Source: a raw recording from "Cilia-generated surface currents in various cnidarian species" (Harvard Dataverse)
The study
Live cnidarians of many groups (corals, anemones, corallimorpharians, zoanthids, octocorals, hydrozoans, jellyfish and others) were filmed with fluorescent beads to trace any water movement along the body surface. Usually three specimens or colonies per species; no treatments or controls are recorded.

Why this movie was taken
It is one recording of this survey, not chosen for what it shows. It films a live Anemonia cf. manjano, a solitary polyp with tentacles around an oral disc; its orientation is not recorded. A concentrated suspension of 63-75 µm beads was applied, at an unrecorded time. Magnified colour video, red fluorescence lighting. Beads are bright dots, clumps or clouds, and discs when out of focus; glow enlarges them. Neither tissue nor cilia are labelled. Beads can also move by sinking, leftover flow from application or the animal's own movements, and can stick in mucus. Whole-view shifts and focus or brightness changes can come from the camera or operator. The round black border is the edge of the optics. Single view, 300 frames, 0.1668 s apart (one in 5 kept), 12.0 to 61.9 s of a 156 s video, excerpted for a steady view; times assume 29.97 frames/s is real time. Cropped, gamma 0.7; scale unknown.

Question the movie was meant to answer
Do beads move along the surface of this anemone, and if so where, in which direction and how fast?

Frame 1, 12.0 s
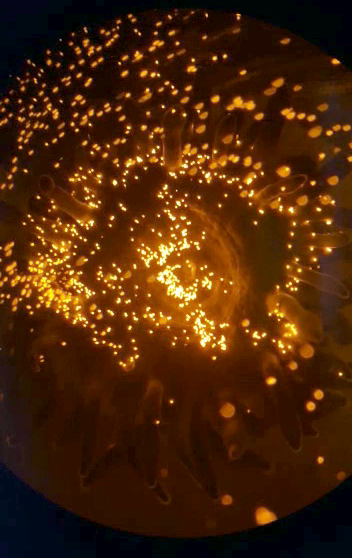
The animal is a sea anemone polyp, apparently seen face-on: a crown of hollow tentacles surrounds an oral disc, with the single mouth leading through a pharynx into the gut cavity. Muscle acting against fluid in that cavity sets tentacle posture. In other anemones, epidermal cilia drive water and mucus over the disc and along the tentacles, often outward toward the tips to shed debris, while ciliated grooves in the pharynx draw water inward. Whether this species moves particles in such a way, along which paths and how fast, is what the beads test; the cilia themselves are unlabelled.

The polyp is open and relaxed rather than contracted, with slender tentacles extended all around a broad, exposed disc. Many sharp beads lie over the disc, densest around its raised, curved central folds, probably the mouth and its lips. Others gather among tentacle bases, especially on one flank, while the opposite arc of disc and some tentacles are nearly bare. Blurred beads beyond the crown lie at other depths, in the water or on the substrate. This uneven load could reflect where beads were dropped, mucus trapping or earlier transport; a single frame cannot separate these or show ciliary flow.

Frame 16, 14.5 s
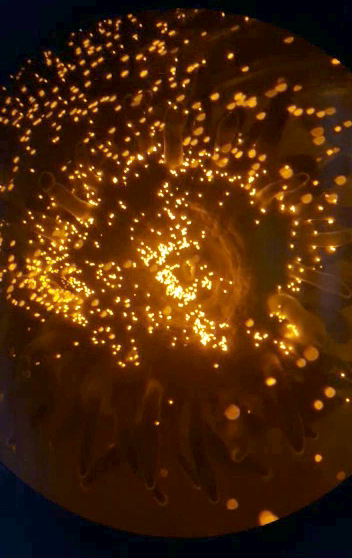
The oral disc is slowly widening, and most surface beads ride on it while water streams past. Sharp beads on the disc, its margin and the tentacle bases spread apart together by about 1.3% in 2.5 s, equally along both axes, as if fixed to a stretching sheet. Margin beads therefore move outward by about 1% of the disc's width without being transported over the tissue. Relaxing disc muscle or rising pressure in the gut cavity could do this. The view itself holds still.

Beyond the upper crown, a stream runs sideways around the animal from the heavily loaded flank, at up to about 8% of the disc's width in 2.5 s. Slightly blurred beads on that flank slip toward the disc by 3-4%, while some past the opposite flank drift away. Cilia driving water toward the tentacle tips should instead carry beads outward all around, so residual or ambient flow is more likely here.

The tentacles stay extended with only slight bending.

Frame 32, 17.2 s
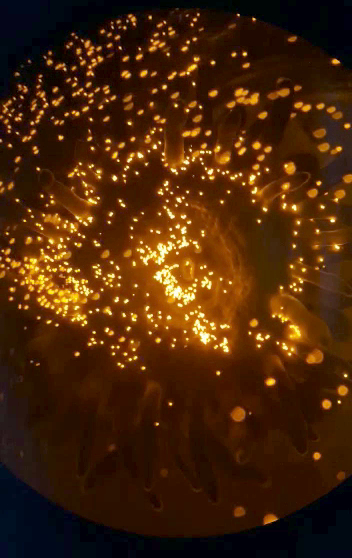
The disc keeps widening, by about 1.7% in 2.7 s, so the outward creep of beads at its edge is carriage on stretching tissue rather than travel across it. Sharp beads on the lips, disc and tentacle bases fit one even expansion, which implies adhesion, perhaps by mucus, or trapping in folds. Slow muscle relaxation or filling of the gut cavity could drive it.

Above this sheet, water carries particles along paths that fan apart. Blurred beads past the right-hand flank and the bare arc drift outward. On the loaded side, a blurred clump over the tentacles moves outward and partly sideways, mostly by 3-7% of the disc's width. Beyond the upper crown, the sideways stream is faster, at about 9% in 2.7 s.

Ciliary outward transport is plausible for the fanning beads, but spreading residual flow would look similar, and many of them are out of focus and so probably above the surface. Tentacle posture hardly changes.

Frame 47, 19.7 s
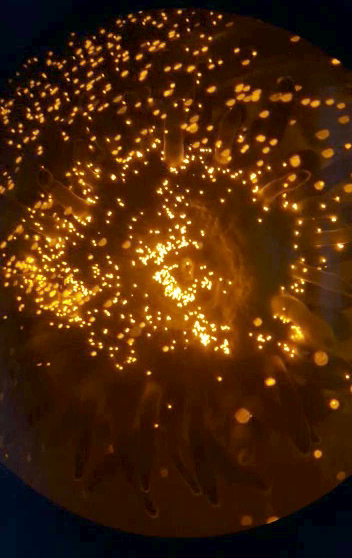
Water over the anemone moves faster than the layer holding particles on its surface, and the flow is not purely outward. A few blurred beads over the loaded half of the disc slide mostly around the mouth rather than away from it, by about 4-5% of the disc's width in 2.5 s, past sharp beads held on the tissue. The blurred clump over the tentacles continues outward and sideways, while beyond the opposite flank drift stays mainly outward. Outside the crown, one sharp bead moves toward the polyp as its neighbour hardly moves. Leftover circulation fits this mixture better than ciliary transport alone.

The disc goes on widening, by about 1.5%. Sharp beads at its margin and tentacle bases shift outward by up to 1% of its width, but they do so in proportion to their distance from the mouth. Stretching tissue explains that better than cilia. Beads at the probable lips stay in place, with no visible ingestion, and the tentacles hold their posture.

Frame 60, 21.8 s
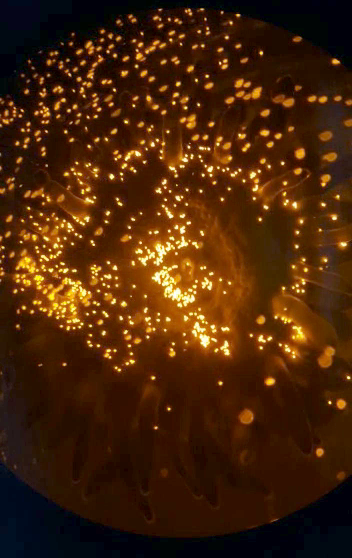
Water just above the polyp keeps sliding past the surface load, at speeds that differ over short distances. Blurred beads over the loaded half of the disc travel steadily around the mouth, the fastest by about 5-6% of the disc's width in 2.1 s, while sharp beads on the probable lips stay put. Another softly blurred bead glides from base toward tip over a tentacle on that flank.

Outside the crown, the inward-moving bead advances by about 8% while its neighbour hardly moves. One is probably in flowing water and the other resting or stuck.

The disc widens by a further 1.4%, now carrying beads at its lower margin outward by about 1% of its width and those beside the bare arc by half that. This unevenness fits a stretching, slightly shifting disc, so the margin beads give no sign of a ciliary current. Some tentacle tips also shift outward slightly, perhaps by the same inflation.

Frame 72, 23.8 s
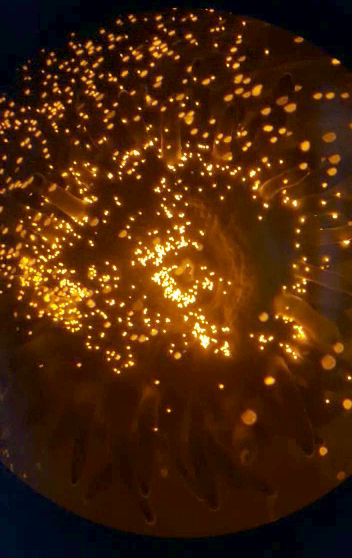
Water over the loaded half of the anemone is splitting rather than circling one way around the mouth. Toward the upper tentacles, one blurred bead above the disc moves obliquely outward by about 5% of the disc's width in 2 s, and the bead passing over a tentacle advances about 6-7% toward the tip. Nearer the lower margin, blurred beads drift the opposite way around the mouth by about 3%. My earlier suggestion of leftover circulation was therefore too simple.

Cilia pushing water outward could help feed such a divergence, but ambient flow spreading around the polyp would do the same. Below the disc, one bead still travels sideways along the crown by about 7% beside a stationary neighbour, which outward ciliary transport alone does not explain.

The sharp load on the lips, disc and most tentacle bases stays attached, probably by mucus or in folds, and rides on a disc that widens by another 1.2%. The tentacles barely move, so the widening is too slow and small to drive these drifts.

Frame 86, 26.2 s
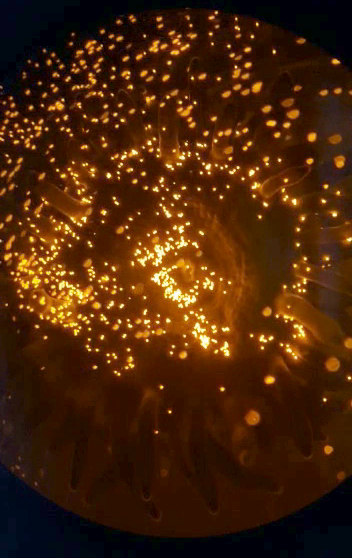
The flow above the polyp still divides around the disc, and on the loaded flank it is drawing the bead cloud apart. Over that half, a blurred bead reaches the base of a thick tentacle and passes over it, moving outward by about 5% of the disc's width in 2.4 s, while those near the lower margin drift 2-3% the opposite way around the mouth. The dense pile over the tentacles loosens into separate beads, exposing a tentacle tip beneath.

Opposing this, a few small beads slip inward from the upper loaded margin by about 4-5%. They are nearly as sharp as the attached beads, so they probably travel close to the surface, where cilia could reach them, although a low ambient flow or sinking would look alike.

The disc's widening slows to about 0.8%, with a slight twist of about half a degree, which hints at muscle or slow elastic settling. Beads on the lips keep their arrangement, with no visible ingestion.

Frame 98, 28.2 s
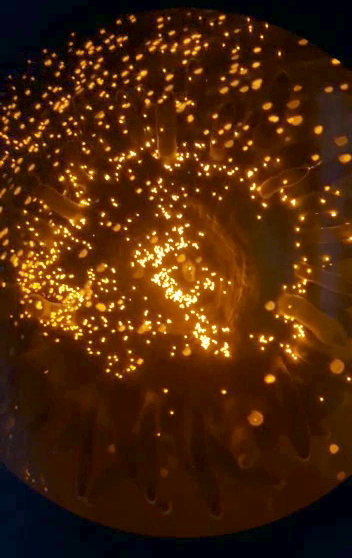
The disc has stopped widening and now turns slightly, while tentacles make small movements of their own. Its attached beads show no net expansion over 2 s but rotate together by about 0.7 degree, and the loaded margin shifts by about 1% of the disc's width. In the lower crown, one tip swings sideways by about 4-5%, and a neighbouring tip bends back. Muscle and current cannot be separated for the tentacles, but the disc's turning makes muscle a fair candidate.

Beyond the bare arc, blurred beads drift outward by about 3%, while many above the upper crown slide sideways around it and one beyond the lower flank still creeps inward. A few sharp beads slip inward over the loaded margin by 3-4%. This mixture does not fit outward ciliary pumping alone.

The soft-edged oval within the central folds looks like the mouth opening. A blurred bead passes above it, and one sharp bead on its rim edges about 1% of the disc's width toward the slit.

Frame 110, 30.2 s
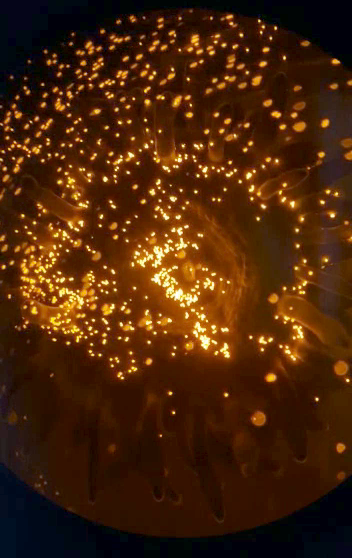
The lower tentacles are swaying together while the disc beneath them also shifts, so part of the sway may be the polyp leaning. Three neighbouring tips swing the same sideways way by about 4-5% of the disc's width in 2 s, gradually, while sharp beads nearer their bases shift only 1-2%. That gradient suggests tentacles pivoting at their bases and carrying beads with them. Attached beads along the upper margin and loaded flank move together by about 1%, although many beads beyond the animal stay put. A bead outside this part of the crown travels the same way by about 3%, so the current may add to the bending.

Blurred beads over the lower loaded margin drift the same way by 3-4%, while one nearer the disc's centre goes toward the upper crown, so the divided flow persists. Past the upper right-hand flank, beads still spread outward.

The sharp bead at the mouth moves a further 1% from the rim to the slit. The rest of the lip load holds its place.

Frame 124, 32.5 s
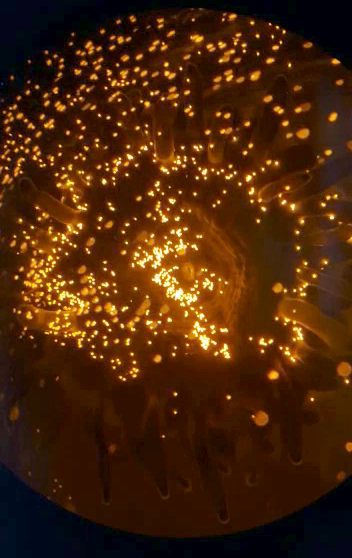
The mouth probably takes in a single bead. The sharp bead that slid from its rim to the slit dims and disappears there at about 31.5-32.5 s, while the lip beads beside it stay sharp and bright. It has most likely passed inside; a fold closing over it would look the same. In corals, ciliary flow can carry particles toward the mouth [PMC7200650, PMC13319206], but lip muscle could also have moved this one.

The lower tentacles keep bending, but unequally. The outermost tip toward the loaded flank swings toward the crown's midline by about 6-7% of the disc's width in 2.3 s and its neighbours by 3-5%, while a tip on the opposite side bends back by about 2%. Individual muscle action or local eddies could cause this, on top of the polyp's slow lean.

Above the loaded half, one blurred bead advances about 6% obliquely outward toward the upper crown. A few sharp beads move the other way, inward over the upper disc, by about 3-4%.

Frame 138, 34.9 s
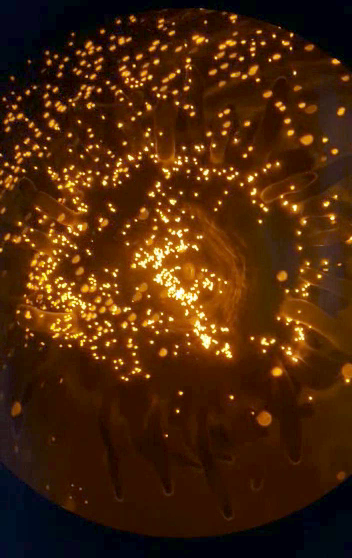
Two layers of water now cross the loaded half of the disc in opposite directions. Small, sharp beads enter between the upper loaded tentacles and move inward toward the mouth by about 6% of the disc's width in 2.4 s. Large blurred beads above the disc head the other way, toward the upper crown, by 6-10%. Past the right-hand flank others leave outward by 3-5%. In black corals, ciliary flow runs toward the mouth and then out toward the tentacles [PMC13319206]; a similar loop is possible here, but slow circulation of the whole dish would also give opposed layers.

The outermost lower tentacle swings another 6-7% toward the crown's midline and its neighbours only about 2%. Just outside it, a small bead group keeps its formation while sliding the same way by about 8%. A current strongest at that edge could bend the tentacles unequally, and the disc itself leans the same way by nearly 1%.

The beads on the lips stay attached, with no further ingestion visible.

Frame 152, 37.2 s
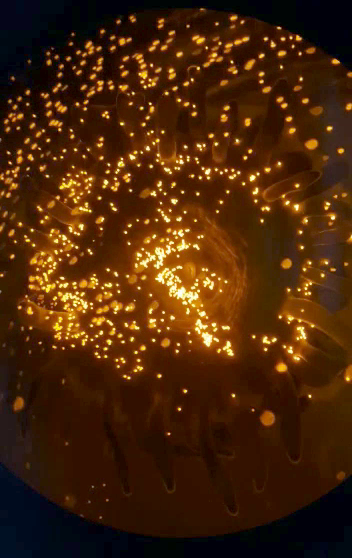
Water low over the animal is feeding beads through the upper loaded tentacles and onto the disc. Beside one of these tentacles, a loose band draws into a compact, rounded patch near the disc margin over 2.3 s, probably where flow slows between tentacles, though beads stuck to a tentacle bending end-on would look alike. Ahead of it, a few sharp beads already cross the disc toward the mouth by about 6% of its width.

Higher up, the blurred bead heading toward the upper crown advances another 8%, against this inward movement. Above the upper crown, a small cluster slides sideways by about 6-8% past elongated, blurred neighbours that stay put and so probably rest on the substrate. Outside the lower crown, the small group moves about 8-10% while the outermost tentacle swings only 3-4%, so the tentacle does not simply carry it.

The lips and disc shift together by about 1% while those resting beads stay still. The polyp itself is therefore leaning, slowly, probably by column muscle or passive drag.

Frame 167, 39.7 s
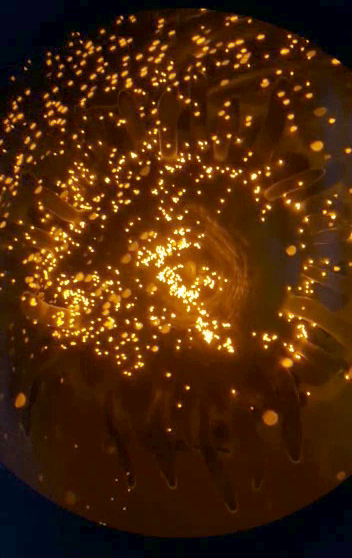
The bead patch on the loaded flank is opening, and its beads are streaming inward over the disc. Small beads leave the patch and nearby tentacle bases and move toward the mouth by about 5% of the disc's width in 2.5 s. They are as sharp as the attached beads they pass, so they travel at nearly the same height, close to the tissue. They had not been bound in firm mucus. Cilia beating toward the mouth could carry them, but a low ambient current or sinking down a sloping disc could too.

Above them, the blurred bead heading for the upper crown goes the opposite way by about 10%. The small cluster above that crown slides sideways by about 9%. Outside the lower crown, the bead group advances about 10% and reaches the outermost tentacle's tip, which moves only 2-3%.

The disc, with its attached beads, shifts 1% toward the upper crown and looks about 1% shorter along that direction, consistent with the polyp tilting. The lip beads stay attached.

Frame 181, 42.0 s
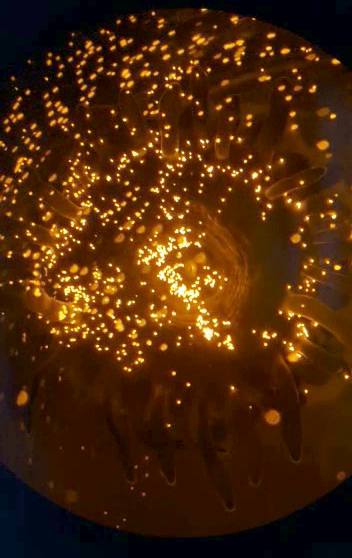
A stream of beads is now crossing the disc close to its surface, from the upper loaded tentacles toward the mouth. These small, sharp beads advance by about 7% of the disc's width in 2.3 s and slide between attached beads that keep their places. Blurred beads higher up move outward to the upper tentacle bases by about 9%. Opposed layers fit a circulation that runs inward along the tissue and outward above it, whether driven by cilia or by water turning in the dish.

Outside the lower crown, the bead group advances another 10-12%, turns slightly inward and passes the outermost tentacle's tip into the gap beside it. That tip hardly moves, so the drag I favoured at 39.7 s is less certain. Near the thick tentacle, a bead still follows the disc edge, by about 6%.

A blurred particle becomes visible above the mouth, but its origin is unclear. The polyp continues to tilt slowly, and the attached lip beads show no further ingestion.

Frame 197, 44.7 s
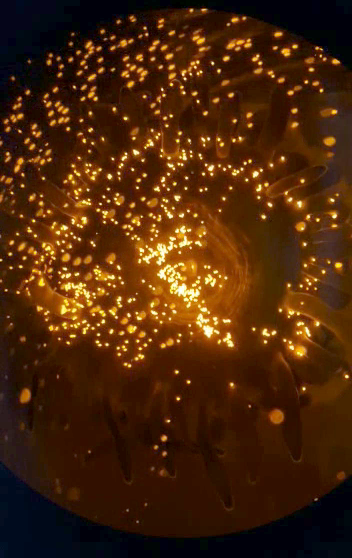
The stream close to the disc strengthens, carrying beads from the upper loaded flank toward the mouth. Eleven sharp beads that could be followed move inward by a median of 7-8% of the disc's width in 2.7 s, the fastest by about 14%, past attached neighbours. Particles are thus moving along the surface, though whether cilia or low water flow propels them is not shown.

Higher water runs mainly the other way. Blurred beads above the disc drift toward the upper tentacles by 8-12%, and the particle over the mouth joins this path past undisturbed lip beads, so passage in overlying water is likelier than expulsion.

In the lower crown, the bead group that entered the gap turns more inward, advancing about 10%, and reaches the next tentacle without visibly sticking. That tentacle's tip draws back only about 2%, so it is not towing the beads.

The attached load shifts together by about 1% while beads resting outside the animal do not, so the polyp is still leaning.

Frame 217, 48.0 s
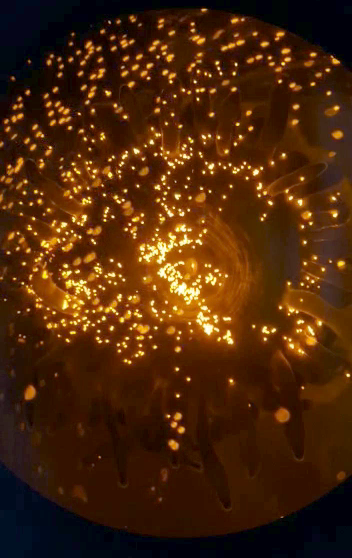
Beads travelling low over the disc are now reaching the lips. Fourteen sharp beads from the upper loaded flank move toward the mouth by a median of about 12% of the disc's width in 3.3 s. They form the densest surface stream so far, with attached beads standing still among them. Blurred beads above the disc, including the one that crossed the mouth, advance the opposite way, toward the upper crown, by 13-15%.

In the lower crown, the bead group moves inward by about 12% and blurs as it goes, probably lifting off the focal plane. It may feed the higher return layer. Such a loop could be driven by cilia sweeping the surface toward the mouth, or by ambient circulation that the animal merely interrupts.

One lower tentacle tip draws in by roughly 4% as the beads pass, while a neighbouring tip swings outward by about 8%. Opposite bending this close together suggests individual muscle action, although local eddies remain possible. The disc still tilts slowly with its attached load.

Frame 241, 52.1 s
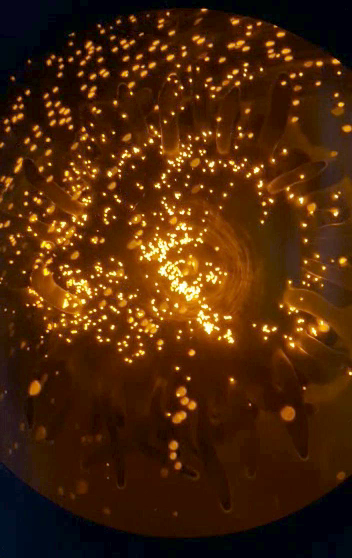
The surface stream is carrying beads onto the lips, and a few continue past the mouth onto the folds that were bare. Sharp beads cross the upper loaded disc by about 14% of its width in 4.1 s, and the first to pass the lips covers about 10%. The attached lip beads do not move with them. Flow that passes the mouth rather than ending there is not simple delivery of food.

The inflow over the lower crown holds as a steady lane. A second bead group follows the first between the same lower tentacles, by about 15%, while the leading group advances about 12% without visibly sticking. Over the disc, blurred beads higher up continue toward the upper crown by about 16%, or outward toward the loaded flank by about 11%, opposite to the surface stream.

The tilt slows: the disc still leans toward the upper crown by about 1% but no longer foreshortens. A tentacle tip beside the lane shifts slightly, and beads now hide the one that drew in.

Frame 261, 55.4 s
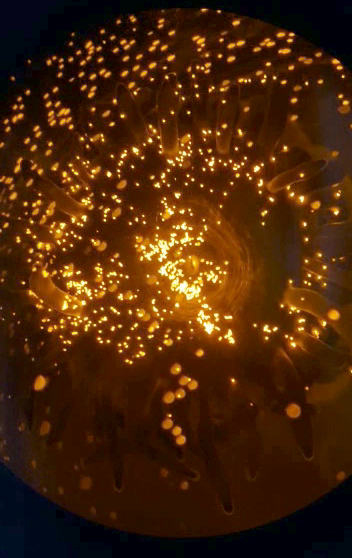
Water low over the disc carries sharp beads across the mouth region, while the overlying layer moves largely against it. Small beads cross from the loaded side by about 10% of the disc's width in 3.3 s, and several pass the lips onto the far folds by about 9%. They are as sharp as their attached neighbours, so movement close to the surface is now clear, though its driver is not.

Over the lower tentacles, both blurred groups advance toward the mouth by about 10-12% with little change in spacing. The leading group slides over small sharp beads that stay put, so this lane lies higher. Above the disc, two blurred beads move about 16% obliquely toward the loaded flank's upper tentacles, and one by the thick tentacle leaves outward by about 7%.

The disc begins to widen again, by about 0.5%, and a bright patch grows along one side of the mouth opening. That could be beads at its edge or the exposed pharynx lining. Lower tentacle tips shift at most 2%.

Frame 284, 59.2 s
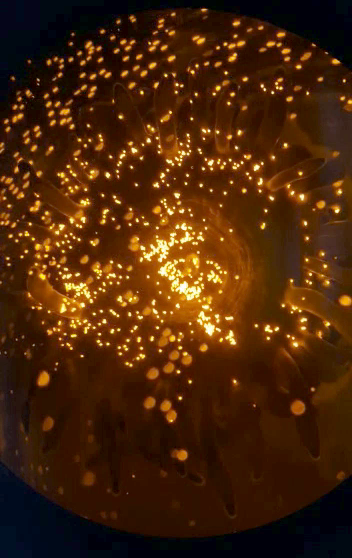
The low stream keeps moving beads over and past the mouth as the disc widens again. At least seven sharp beads cross the lips and far folds by about 9% of the disc's width in 3.8 s, without visibly sticking. The attached load spreads by about 1.1%, as in the earlier widening, so relaxation or refilling may be recurring. The bright patch at the mouth enlarges, but no bead is seen to enter.

Higher up, both blurred groups in the lower lane move toward the mouth by about 14-16%, roughly 4% per second, and the leading beads reach the disc margin. Another blurred bead follows them by about 16%. Blurred beads below the lips advance only about 8%, while a large one past the opposite flank leaves outward by roughly 10%. Opposed layers still fit a loop driven by cilia or by ambient circulation.

Several tentacle tips on the lower right-hand side swing sideways by 3-4%, across the lane rather than along it. Muscle or a local eddy is more likely than drag from the lane.

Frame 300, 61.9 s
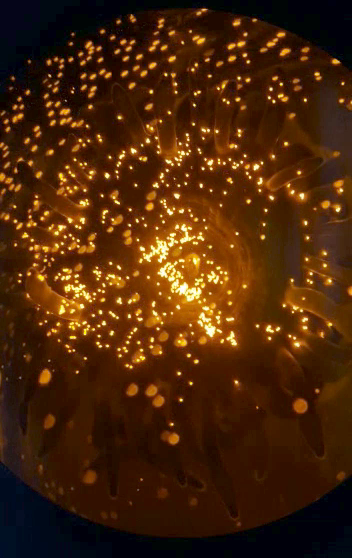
The two water layers over the anemone still oppose each other. Higher up, both blurred groups in the lower lane veer toward the loaded flank, moving obliquely inward by about 10-11% of the disc's width in 2.7 s, and blurred beads farther along cover a similar distance toward that flank's upper tentacles. The slowing I noted at 59.2 s was therefore temporary or local. Below them, sharp beads continue away from that flank, across the lips and far folds, by about 6%.

Currents running opposite ways at two heights fit a circulation loop better than a single cross-flow. Cilia beating from the loaded flank across the mouth could power its lower limb, and so could slow turnover of the surrounding water. Many attached beads still hold their arrangement, so adhesion differs from bead to bead.

The disc widens by a further 0.7%. A blurred particle slides off the central folds, leaving the mouth clearer, with its bright patch enlarged. No bead is seen entering or leaving. Several lower tentacle tips splay apart by only about 2%.

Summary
The anemone stayed open, but its disc was not still. From 12.0 to about 26 s it widened by about 8% in both directions, carrying attached beads outward; it then turned slightly, leaned and foreshortened until about 48 s, and widened again by 2-3% by 61.9 s. Beads resting outside the animal stayed put, so this was the polyp moving. Most beads on the lips and disc remained attached, probably by mucus or in folds.

Water moved past them in layers. A stream ran sideways around the upper crown. The dense pile on the loaded flank loosened from 26.2 s; a patch beside another tentacle formed by 37.2 s and opened by 39.7 s. From then, many small, sharp beads streamed across the disc to the lips, and from about 50 s onto the far folds. Large blurred beads above went mostly the opposite way, toward the upper crown and loaded flank, joined from 42 s by an inward lane over the lower crown. One bead slid from the mouth's rim to its slit and vanished at about 32 s, a probable ingestion. Tentacles bent slowly, by muscle, current or both.

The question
Yes, some beads move close to the surface. They run from the upper loaded flank to the mouth and then past it, at about 2-3.5% of the disc's width per second (37-62 s). They are as sharp as the attached beads, which show they share nearly the same height. Higher, blurred beads travel the other way, the fastest at roughly 4% per second, and the stream around the upper crown runs at about 2-3.5%. Outward creep at the margin was disc widening, not transport. What drives the low stream is not shown. Cilia are a good candidate, since in black corals ciliary flow runs toward the mouth and then out toward the tentacles [PMC13319206]. Ambient circulation or sinking could look the same, and the stream's passing beyond the mouth weakens a pure feeding current. Absolute speed is unknown: no scale is given, and the file labelled specimen #3 shows this same recording running 3.5 times faster, so the true time base is uncertain and that file is not a replicate.

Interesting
1. The disc widened, tilted and widened again within 50 s. The measurement is firm; muscle relaxation or changing gut pressure is a guess. It could mimic outward ciliary transport at the margin. Tracking tissue landmarks with a muscle relaxant would test it.

2. Water near the disc and water above it ran in opposite directions. A ciliary loop or convection in the dish could do this. Confidence is high for the opposed directions, moderate for the heights and low for the cause. Side-view filming, before and after stopping the cilia, and beside a dummy anemone, would separate them.

3. One bead apparently entered the mouth while hundreds on the lips did not. Adhesion may have held the rest. Confidence is moderate, since a fold could have covered it; recovering beads from the gut would settle it.

